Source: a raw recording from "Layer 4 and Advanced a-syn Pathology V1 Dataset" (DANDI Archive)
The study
Alpha-synuclein preformed fibrils, which seed Lewy-like aggregates, were injected into mouse primary visual cortex (V1). Neuronal calcium was then imaged in vivo, in layer 4 (3-6 months after injection) and at an advanced stage (11-13 months).

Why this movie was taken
It is one of many runs, spontaneous or visual, collected to follow V1 activity; it was not chosen for its content. Live Thy1-jRGECO1a mouse 1229, 12 months after injection; fibrils or control is not stated. Two-photon imaging of jRGECO1a, a red calcium indicator in excitatory neurons that brightens when they fire; it does not label aggregates. The run is labelled DG, read as drifting gratings; stimulus times are not stored. Left: fluorescence, fixed contrast. Right: dF/F in the same field against each pixel's 30th percentile in this clip, black 0% to white +36%; fine speckle is noise, embossed edges are tissue motion. The clip covers 59.6 s, 150 frames about 0.4 s apart, each averaging 4 raw frames (10 Hz), from raw frames 139-738 of 1500. Frames were rigidly aligned (shift up to 1 px) and smoothed in time and space, so brief events are blurred. Bleaching is uncorrected. Scale not recorded; orientation may be rotated or mirrored.

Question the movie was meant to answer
Does calcium fluorescence change in this V1 field during a visual stimulation run, and if so where and when?

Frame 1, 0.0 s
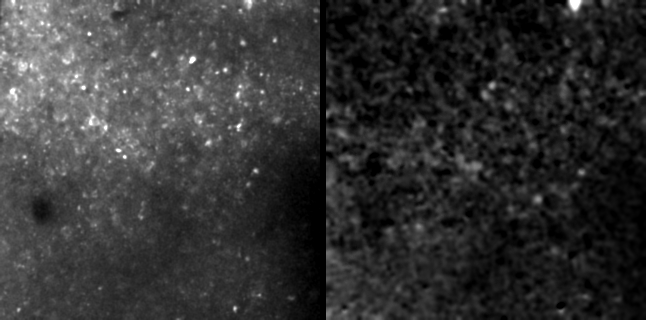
Excitatory neurons of mouse visual cortex are mostly near their resting calcium at this moment, with a few local exceptions. When one of these cells fires, voltage-gated channels admit calcium, jRGECO1a binds it and brightens within tens of milliseconds, then dims over several hundred milliseconds as pumps and exchangers clear the calcium. In healthy V1, drifting gratings drive orientation-tuned cells through thalamic and local cortical input, while inhibition keeps firing sparse. The run asks whether such activity appears in a cortex that may have carried alpha-synuclein pathology for a year, though this animal's treatment is unknown.

Faint somata, some ring-like because the indicator is largely excluded from nuclei, sit in a haze of dendrites and axons. The compact bright puncta may be processes or indicator trapped in lysosomes, as reported for jRGECO1a elsewhere; they are not labelled aggregates. The dark round gap is probably a blood vessel, and the dim side probably reflects vessel shadow or uneven expression or depth.

One structure at the field's edge is already above the +36% ceiling, consistent with a strongly active cell, although motion at the border could contribute. Inside the field, a few small spots and a weak patch rise modestly, with no population-wide response.

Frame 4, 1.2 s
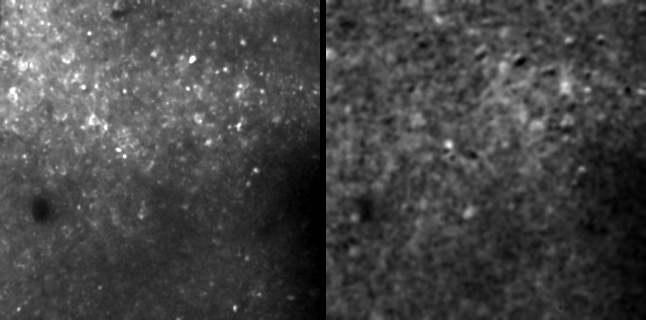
Calcium rises together across much of the local network, most clearly at 1.2 s, after little change at 0.4 s and a slight rise at 0.8 s. The gain is diffuse, about 7% in the well-labelled neuropil and 3-5% in dimmer tissue, with a few soma-sized patches standing out, so it probably sums many weakly active dendrites and axons rather than strong firing in a few cells. Grating onset or an arousal or movement-related input could recruit the tissue this way; without stimulus times they cannot be separated. The compact bright puncta do not brighten with the haze, which argues against stronger excitation light. The vessel gains a similar fraction on its dim signal, as scattered neuropil light would produce, so its dark look is no test.

The tissue also shifts at 1.2 s, as paired bright and dark edges at puncta show, so a small focus change may contribute. The brightest spot, beside such dark edges, may be displacement rather than firing.

The border structure shrinks by 0.4 s and nearly vanishes by 0.8 s, which fits either calcium clearance or movement out of view, so my active-cell reading there stays uncertain.

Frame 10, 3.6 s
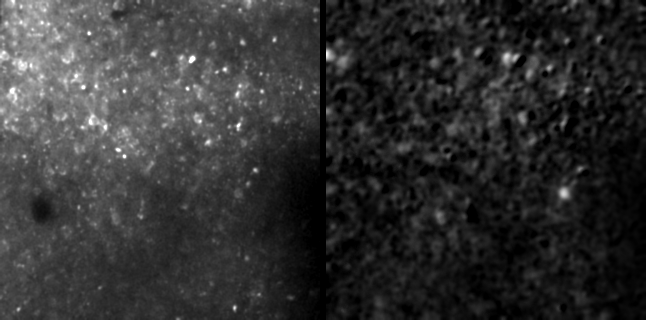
The shared calcium rise crests at about 1.6-2.0 s, 13% above its start in the well-labelled tissue, then drains away, and the network is close to rest by 3.6 s. The fall takes roughly 1.5 s, slower than a single brief jRGECO1a transient would usually need, so the input to these dendrites and axons probably tapers off rather than stopping at once. The compact bright puncta change by only about 4% during this fall of about 10%, so a loss of light or a change in blood volume, which would scale both alike, can explain at most part of it; a slow focus shift may add a little. The vessel follows the tissue in proportion, probably through scattered light.

Individual cells keep their own timing within this wave. One soma-sized spot below the centre peaks with the neuropil and is gone by 2.4 s. Spots beside the vessel and near one border are bright at 2.4-2.8 s, as the neuropil fades. Another, near the dim side, appears at 2.8 s and is brightest at 3.6 s, against a quiet background. Such staggered, sparse firing could reflect different tuning or spontaneous activity; without stimulus times, neither can be assigned.

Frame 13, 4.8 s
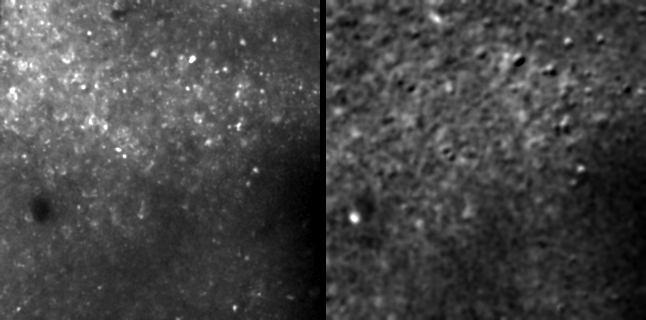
Calcium climbs across the local network again: the neuropil is quietest at 4.0 s, lifts slightly at 4.4 s and is about 9% higher by 4.8 s. As in the first wave, the gain is strongest in the well-labelled tissue, while the compact bright puncta change by about 1%, so many dendrites and axons are probably being driven weakly together and a change in excitation light is unlikely. The vessel and dim side brighten too, by 5-6% of their faint signal, probably as scattered light from the tissue around them. The onset comes about 3.6 s after the first, which could suit repeated gratings, but two events cannot establish a rhythm, and spontaneous or arousal-linked input remains possible.

Individual cells again differ in timing. The cell near the dim side fades at 4.0 s and is almost gone by 4.4 s, as expected when calcium is cleared after firing. A compact spot beside the vessel starts faintly at 4.4 s and becomes the brightest by 4.8 s, probably an active cell or process. Another, near the far border, is brightest at 4.4 s and fades as the neuropil rises. The streak beside the dark gap at the opposite edge may be displacement.

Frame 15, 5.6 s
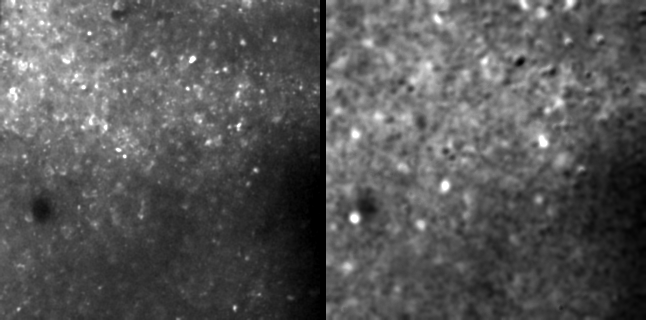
The second wave keeps building, and several neurons now stand out strongly above the shared neuropil rise. Calcium climbs through 5.2 s and is about 15% above its 4.0 s low at 5.6 s, so input to these dendrites and axons is probably being sustained for over a second. The embossed motion pattern weakens as the signal grows, and the compact bright puncta hold their brightness, which together favour calcium over displacement or extra light, although dark edges persist at some puncta.

The compact spot beside the vessel stays bright throughout, as repeated firing would produce. One cell below the centre emerges at 5.2 s and is intense by 5.6 s; another toward the dim side follows a similar course. Of two spots near the border by the vessel, one stays bright from 5.2 s while its neighbour is already fading at 5.6 s. This looks like a sparse subset firing within a weak population drive, possibly cells sharing visual tuning, but arousal-linked or spontaneous activity fits too. Bright spots at the far edge may be partly motion.

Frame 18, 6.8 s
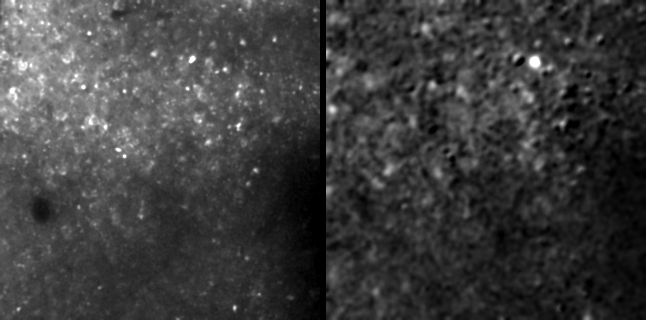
The second wave crests at about 5.6-6.0 s and loses a little over half its height by 6.8 s, leaving the neuropil still clearly above rest. Most of that fall takes about 0.8 s, somewhat faster than the first wave's, so input to these dendrites and axons probably eases quickly without stopping, while pumps and exchangers clear calcium. Motion relief strengthens again at 6.8 s, so a focus shift may exaggerate the drop slightly. The crests lie roughly 4 s apart, which fits repeated gratings but still does not prove them.

The active cells switch off in sequence: the spot beside the vessel and the cell toward the dim side fade by 6.0 s, while the cell below the centre stays intense then and is lost by 6.8 s. Another spot, rounded and close to the brightest punctum, appears strongly at 6.4 s and persists at 6.8 s as the neuropil quietens. Its neighbouring dark punctum was already dark before it appeared, so firing is more likely than displacement, perhaps a differently tuned or late-responding neuron.

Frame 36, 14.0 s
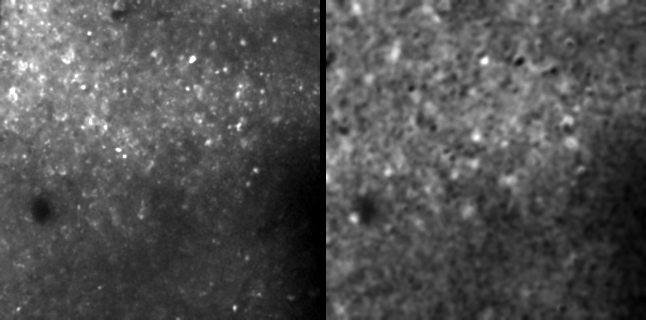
Shared calcium lifts only slightly at 7.6-8.0 s, sinks to its lowest in this interval at about 9.6-10.8 s, still a little above the rest of 4.0 s, and then recruits twice. It crests at 12.0 s, dips partly at 13.2 s and is higher still by 14.0 s. The compact bright puncta stay constant through these rises of about 8-9%, so calcium in labelled dendrites and axons is the likelier source than light. The roughly 4 s spacing of the first crests does not hold in the neuropil, since none comes near 10 s; irregular arousal-linked input is possible.

Single neurons fire partly independently, and some keep nearer to that interval. The rounded cell by the brightest punctum, active at 6.4-6.8 s, rises again more weakly at 10.8 s; a cell beside the dim side peaks at 8.8 and 12.8 s, as repeated stimuli might produce. A soma between the vessel and the centre flares at 10.0-11.2 s, against the quiet background, and is largely down by 12.0 s. A scattered group lights at 12.4-12.8 s, as the first crest falls. The spot beside the vessel, probably the one active earlier, returns at 11.6 s and weakens by 14.0 s.

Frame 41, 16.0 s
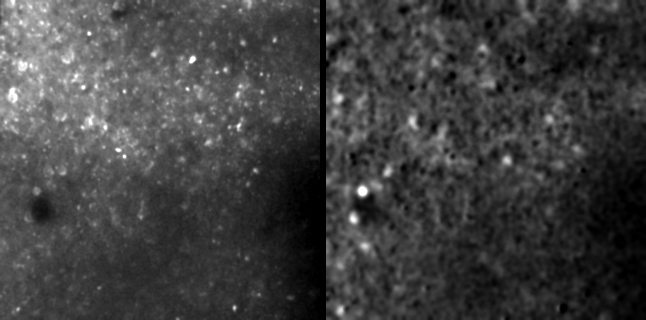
The broad calcium wave crests at about 14.4 s and is a little over halfway back down by 16.0 s. This decline is slower than the first wave's, so input to the dendrites and axons probably tapers as pumps and exchangers catch up; the compact puncta soften by about 5% near 15 s, so a slight focus change may add to the early fall.

Individual neurons relay through this decline. A cell near the centre peaks at 14.4 s and is lost by 15.2 s, while one toward the dim side peaks at 14.8 s, holds to 15.2 s and then fades. As these subside, a soma beside the vessel, briefly active near 12 s, strengthens from about 14.4 s and becomes intense by 15.6-16.0 s. Its rounded body also emerges in the raw fluorescence, which supports firing over an edge artefact. The earlier spot at the vessel's rim, dim since 14.4 s, returns at 15.6 s. These late cells may receive different input or tuning, or fire spontaneously; vessel proximity alone does not imply a shared cause.

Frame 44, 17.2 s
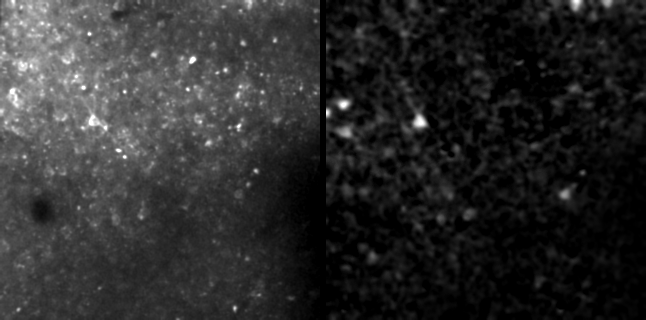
A new set of neurons lights up as the network falls nearly silent. The neuropil, already low at 16.0 s, sinks through 16.8 s and is almost dark by 17.2 s, probably because shared input has ended and calcium is being cleared. The two cells at the vessel hold at 16.4 s, dim by 16.8 s and are nearly gone by 17.2 s, while a cell near the centre peaks at 16.4 s and follows them down.

In the well-labelled tissue, a triangular soma appears at 16.8 s and strengthens by 17.2 s, with a thin process rising faintly too. This shape suggests a pyramidal neuron whose firing raises calcium in its soma and a dendrite. Two cells near the adjacent border and one toward the dim side also brighten, and a faint ring-like soma fits indicator excluded from the nucleus.

Because these cells sharpen as others vanish, a focus shift could contribute to both changes; the bright far-edge spots are especially uncertain.

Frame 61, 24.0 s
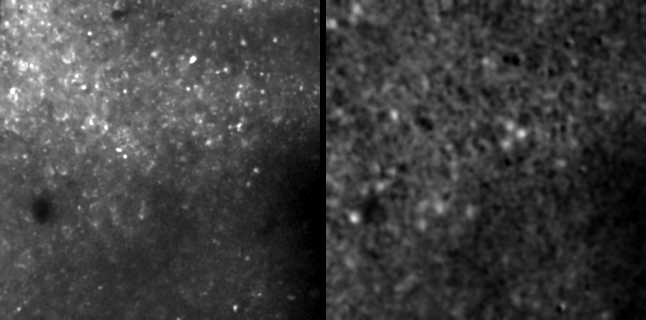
The pyramidal-shaped neuron keeps firing while the network around it is silent. Its triangular soma and thin process stay bright at 18.4 s, after its neighbours at the border have faded, then are lost by 19.6 s. At least 1.6 s of raised calcium suggests repeated spikes, and its different timing weakens my idea that one focus shift explained that whole group.

The neuropil then fluctuates: slightly raised at 19.6 s, near rest at 20.8 s, moderately raised at 21.6 s, low at 22.8 s and broadest at 24.0 s. Shared input is probably arriving in short, uneven episodes. The last rise is about 9% while the compact bright puncta change by 2% at most, which supports calcium, but dark puncta warn of some displacement.

Three spots, at the vessel rim, near the centre and toward the dim side, are already bright at 20.8 s, before the 21.6 s rise, and all are gone by 22.8 s. Two more cells in the well-labelled tissue are strongest at 21.6-22.0 s, with that rise. Only the rim spot clearly returns by 24.0 s, with a different small cluster. Recurrence at the rim suggests a repeatedly active cell or process; its drive remains unknown.

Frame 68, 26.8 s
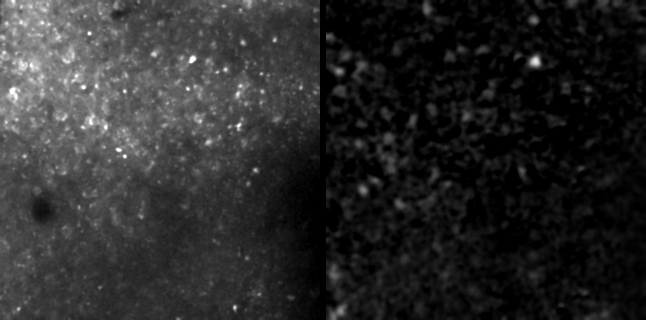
The shared wave ends and firing narrows to a few neurons that take turns in an almost silent network. The neuropil drains mostly between 24.0 and 24.8 s, stays low, and looks nearly dark by 26.8 s, probably because common input has stopped and calcium is being cleared. That last step is only about 3%, with the compact puncta unchanged, so it is a return to baseline rather than a loss of light or focus. The small cluster and the rim spot fade with the wave.

One cell in the well-labelled tissue, also active at 21.6-22.0 s, runs against this decline: it appears faintly at 24.4 s, strengthens by 24.8 s, is intense at 25.6-26.0 s, then dims and is lost by 26.8 s. A rise this long suggests a train of spikes rather than one. As it fades, the rounded cell by the brightest punctum jumps from faint to intense between 26.0 and 26.4 s and remains bright. It fired strongly at 6.4-6.8 s and rose more weakly near 10.8, 14.8, 19.2 and 23.2 s, so it returns about every 4 s, as repeated gratings would produce. A third cell, toward the dim side, is active at 24.8-25.6 s. The hand-over could reflect different tuning or stimulus phase.

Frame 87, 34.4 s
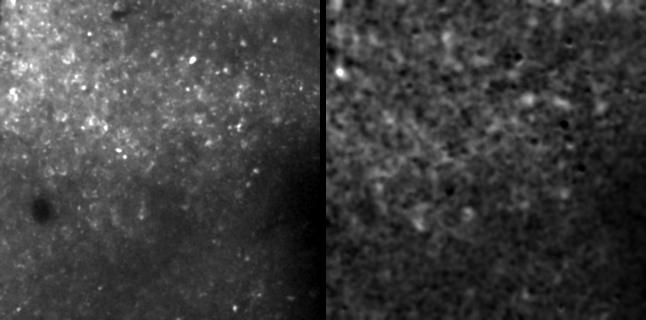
The network recruits, falls back to rest, then recovers into another broad calcium wave. The neuropil rises slightly by 29.2 s, crests near 30.0 s about 11% above its 28.0 s level, drops by as much by 32.0 s, and is 15% higher again by 34.4 s. These swings probably reflect shared input to dendrites and axons starting and stopping.

The near-blackouts at 28.0 and 32.0 s look total because tissue at rest has slipped below the baseline it is compared with; resting fluorescence is by now 5-7% under its 4.0 s level, as bleaching would give. The compact bright puncta lose under 2% from 30.4 to 32.0 s, which argues against lost light or focus.

At 29.6-30.4 s several neurons stand out, including a triangular soma that also brightens in raw fluorescence, matching in position the pyramidal-shaped cell seen earlier. The rounded cell by the brightest punctum peaks at 30.4 s, 4 s after its last burst, which again suits a repeated stimulus. All are lost or nearly so by 32.0 s. A different border cell is intense at 33.2 s, though strong motion relief makes it less certain, and another near the well-labelled edge at 34.4 s.

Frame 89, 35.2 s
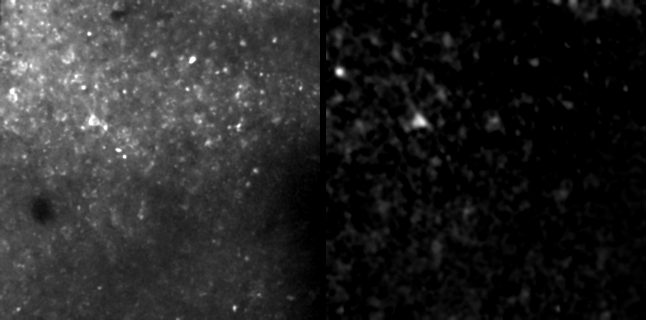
A pyramidal-shaped neuron in the well-labelled tissue fires as the surrounding calcium signal falls. Its soma, only slightly raised at 34.8 s, becomes intense and triangular by 35.2 s and also brightens in raw fluorescence. A thin process leading from its apex rises with it, probably its apical dendrite, where back-propagating spikes can open calcium channels; dendritic input could add to this. It lies where the earlier pyramidal-shaped cell did, so the same neuron again stands out against a quiet network.

The neuropil falls a little by 34.8 s, then by about 6% within 0.4 s, and similarly in the poorly labelled side and over the vessel. The compact bright puncta do not dim at all, so neither lost light nor lost focus explains it; ending input and calcium clearance are likelier. In other Thy1-jRGECO1a mice, visual responses halve within 0.11-0.18 s of their last peak (PMC6181368), so such a fall is fast enough for this indicator.

The cell at the well-labelled border stays bright throughout, strongest at 34.8 s and smaller by 35.2 s, suggesting sustained firing. A weaker neighbour of the pyramidal cell appears at 34.8 s and dims by 35.2 s.

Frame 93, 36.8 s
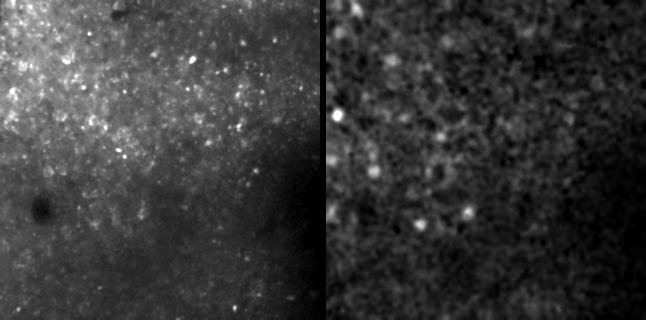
The pyramidal-shaped neuron reaches its strongest signal at 35.6 s, then falls back toward rest as a different set of cells and the neuropil rise. Short processes extend from its soma's corners at the peak, probably its apical and basal dendrites. The soma is dimmer by 36.0 s and lost by 36.4 s, a fall jRGECO1a would report as calcium is cleared after a burst.

Its peak coincides with the quietest neuropil of this stretch, at 35.6-36.0 s. The compact bright puncta lose only about 3% while the haze falls 11% from 34.8 s, so the dark field is mainly the shared signal ending, with at most a minor optical part. A focus shift is therefore a poor explanation for the neuron's rise and loss, and firing remains the better reading.

As the neuropil recovers, a border cell, faint at 36.0 s, is intense by 36.4 s and stays so. A soma beside the vessel and two cells farther toward the centre strengthen by 36.8 s. Renewed shared input probably recruits them together.

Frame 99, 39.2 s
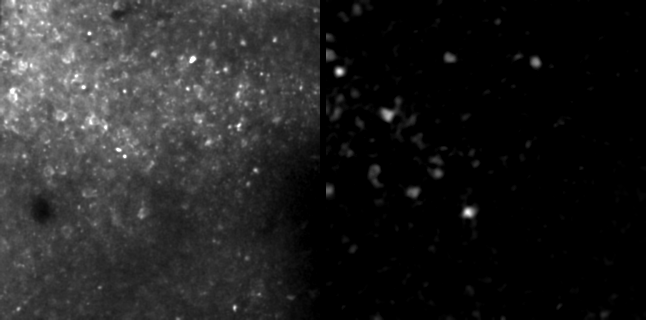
The network lets one group of active cells fade, then recruits another with a new neuropil rise. The border cell stays intense to 37.2 s, fades at 37.6 s and is mostly gone by 38.0 s, as shared calcium dips. By 38.4 s the neuropil is up again and a triangular soma with a short process, probably a pyramidal neuron and its dendrite, fires alongside two compact cells. One of these, below the centre, had been active at 36.8 s, so it probably receives a second burst of drive. Another border cell, last bright at 35.2 s, and the rounded cell by the brightest punctum peak by 38.8-39.2 s. A crescent-shaped soma near the vessel fits indicator excluded from its nucleus.

At 39.2 s the whole field goes nearly black, yet most of these cells remain visible, generally dimmer. The neuropil has lost about 8% in 0.4 s while the compact bright puncta hold, so light loss and refocusing are unlikely; shared input has probably stopped, and the cells' calcium clears more slowly. The triangular neuron lies nearly three soma widths from the earlier pyramidal-shaped cell, so it is a different neuron.

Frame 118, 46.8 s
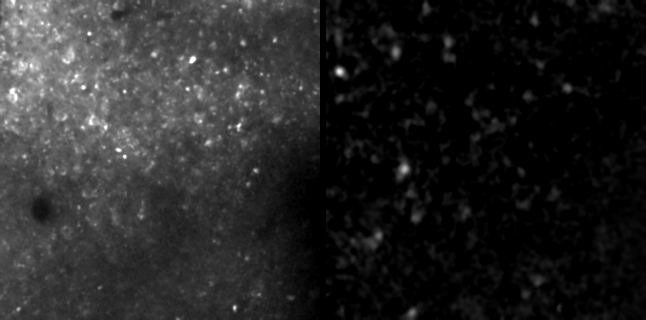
The network empties, then is recruited in three successively smaller waves, with a few neurons returning between them. All the cells lit at 39.2 s are gone by 40.4 s, and the neuropil reaches its low at 40.0 s. It then crests at 42.0 s, 16% higher, at about 44.0 s and again near 46.4 s, with lows at 42.8 s and, shallower, 45.2 s, before falling at 46.8 s. Compact bright puncta do not brighten in the 42.0 s rise, so it is probably shared synaptic input rather than an optical rebound, even though the poorly labelled side rises too. Crests about 2 s apart could come from cell groups driven at different phases of one stimulus cycle.

Individual cells are clearer evidence of firing. One of a close pair in the well-labelled tissue is active at 41.6 s, stronger at 44.4 s and fading by 45.6 s, as is a cell near the vessel. The soma between the vessel and the centre that flared at 10-11 s is the brightest cell at 42.8 s, against quiet neuropil. A second cell in the vessel-side group returns at 46.8 s, as does the border cell from 39.2 s. Such recurrence suggests repeated drive, perhaps shared tuning, though spontaneous bursts fit too.

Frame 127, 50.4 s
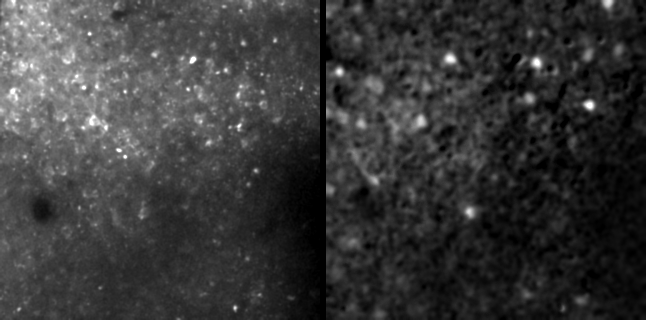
A few neurons fire in turn as the network empties, then many are recruited with the neuropil. A triangular soma, the pyramidal-shaped neuron in the well-labelled tissue, appears at 47.2 s as the border cell dims, and is lost by 48.0 s. By then a cell beside the vessel is intense, its body also visible in raw fluorescence, so it is probably firing against quiet neuropil.

By 48.8 s the field is nearly black and stays so at 49.2 s. The haze has dropped about 7% since 47.2 s while compact bright puncta have not dimmed, so ended input and calcium clearance explain it better than a focus or light change. Recovery starts unevenly at 49.6 s and is broad by 50.4 s, about 20% above the 48.8 s low, the largest rise so far. Shared input probably drives it, as the puncta do not brighten, though motion relief shows some displacement.

The triangular neuron and border cell return, alongside the rounded cell by the brightest punctum and several compact cells. A thin process near the vessel also brightens, probably a dendrite or axon carrying calcium; its parent cell cannot be assigned.

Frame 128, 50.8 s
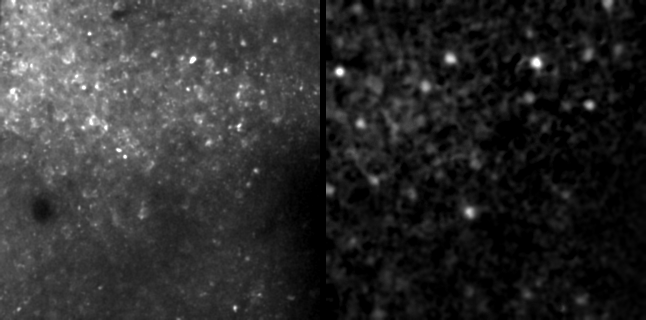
The shared calcium rise recedes within about 0.4 s, leaving a sparse set of neurons still active above a dimmer neuropil. Input to the dendrites and axons is probably easing while calcium is cleared. The neuropil loses about 4%, the poorly labelled side about 3%, and the compact bright puncta nothing, so the fall is not a loss of light; the softer motion relief shows only that the tissue moved slightly.

Individual cells do not follow the neuropil down together. The triangular neuron loses nearly all its signal, in raw fluorescence as well, which fits clearance after a short burst. A neighbour in the well-labelled tissue, only faint before, becomes a distinct rounded soma, and the border cell and the rounded cell by the brightest punctum brighten further, so all three are probably still firing. Several other compact cells hold or dim only slightly, and one toward the dim side weakens.

The thin process near the vessel dims but keeps its shape and its brighter swelling, supporting a real neurite; the swelling could be part of its soma, which remains a guess.

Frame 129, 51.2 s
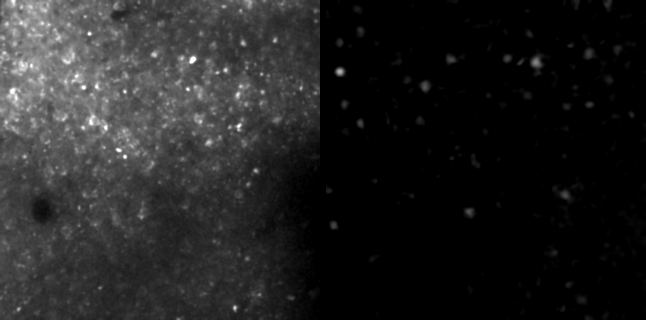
The shared calcium signal drops out within 0.4 s, while many of the same neurons stay above it, mostly dimmer. The neuropil loses about 7%, and the poorly labelled side about 5%, yet the compact bright puncta stay within 1%. As at 39.2 s, lost light cannot explain that, so ending input and calcium clearance are likelier, and the dimming of individual cells probably reflects their own falling calcium.

Differences between cells are informative. The border cell and the rounded cell by the brightest punctum remain the brightest, and the rounded soma in the well-labelled tissue keeps much of its signal, while a neighbour that was brighter falls below it, probably because its calcium is clearing faster. Against the general drop, a cell toward the dim side strengthens and another near the border by the vessel appears, as do weaker ones in the labelled tissue. These may be newly firing, though some could simply be easier to see on the darker ground. The thin process near the vessel disappears and its swelling almost does, fitting a weak signal sinking below the display floor.

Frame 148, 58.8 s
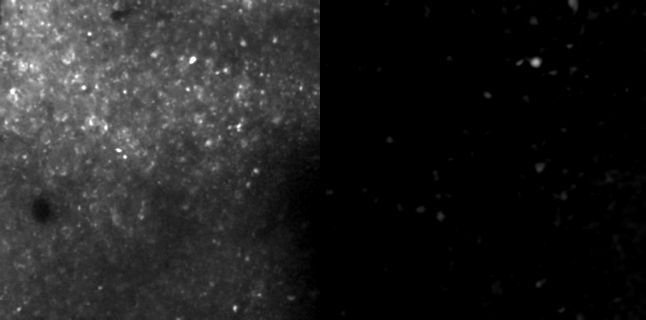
Shared calcium rises three more times, weakly and patchily, then the network falls back to near silence. The neuropil is slightly up by 52.4 s, low at 53.2-53.6 s, highest of this stretch at 54.4 s, at rest by 55.6-56.0 s, modestly raised at 57.2 s and almost gone by 58.8 s. Short episodes of common input to dendrites and axons, 2-3 s apart, fit this best. All three are smaller than the wave near 50.4 s, each only about 3-6% above the low before it, so bleaching alone does not account for the weakness; adaptation or lower arousal could.

Different neurons appear each time. The border cell is gone by 52.4 s, and a different labelled-tissue soma stands out at 53.6 s. Two cells near the vessel and below the centre brighten at 54.4 s, and another below the centre at 55.2 s. One cell is visible at both 56.4 and 57.6 s, so it probably fires repeatedly, while two near the vessel brighten with the neuropil at 56.8-57.6 s.

By 58.8 s the brightest cell, beside the brightest punctum, is the rounded one that was active at 51.2 s. It had risen weakly near 54.8 s and now returns strongly, 8 s after its 50.8 s peak, keeping its roughly 4 s spacing, so stimulus-linked firing is likely.

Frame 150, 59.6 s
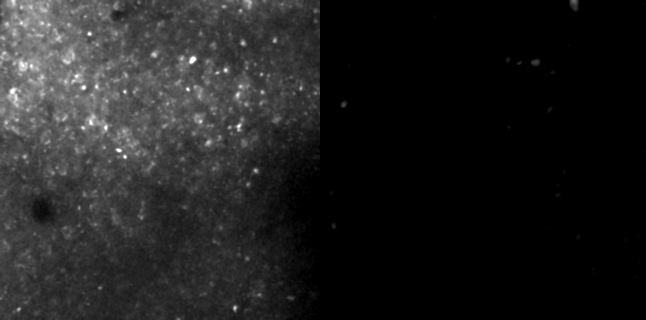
The network ends the clip near rest as the last active neurons wind down one by one. Most weakly lit cells at 58.8 s, including an angular soma toward the dim side and a pair near the centre, are almost gone by 59.2 s. The rounded cell near the brightest punctum stays strong at 59.2 s and drops sharply by 59.6 s. Its later fall suggests firing that lasted a little longer, followed by calcium clearance; the compact puncta barely change as the haze slips a further 2-3%, so lost light or focus is not needed. Displacement applies better to the thin sliver touching that punctum, which hardly changes while the rounded cell fades.

One compact spot at the well-labelled border, faint at 59.2 s, brightens by 59.6 s and may be a newly active cell or process.

Across the clip, shared waves are irregular, but this rounded cell has risen about every 4.0 s from 3.2 to 59.2 s, in bursts of very different height. That regularity favours a repeated stimulus such as the gratings, though without stimulus times the link is an inference, and pathology cannot be assigned as a cause.

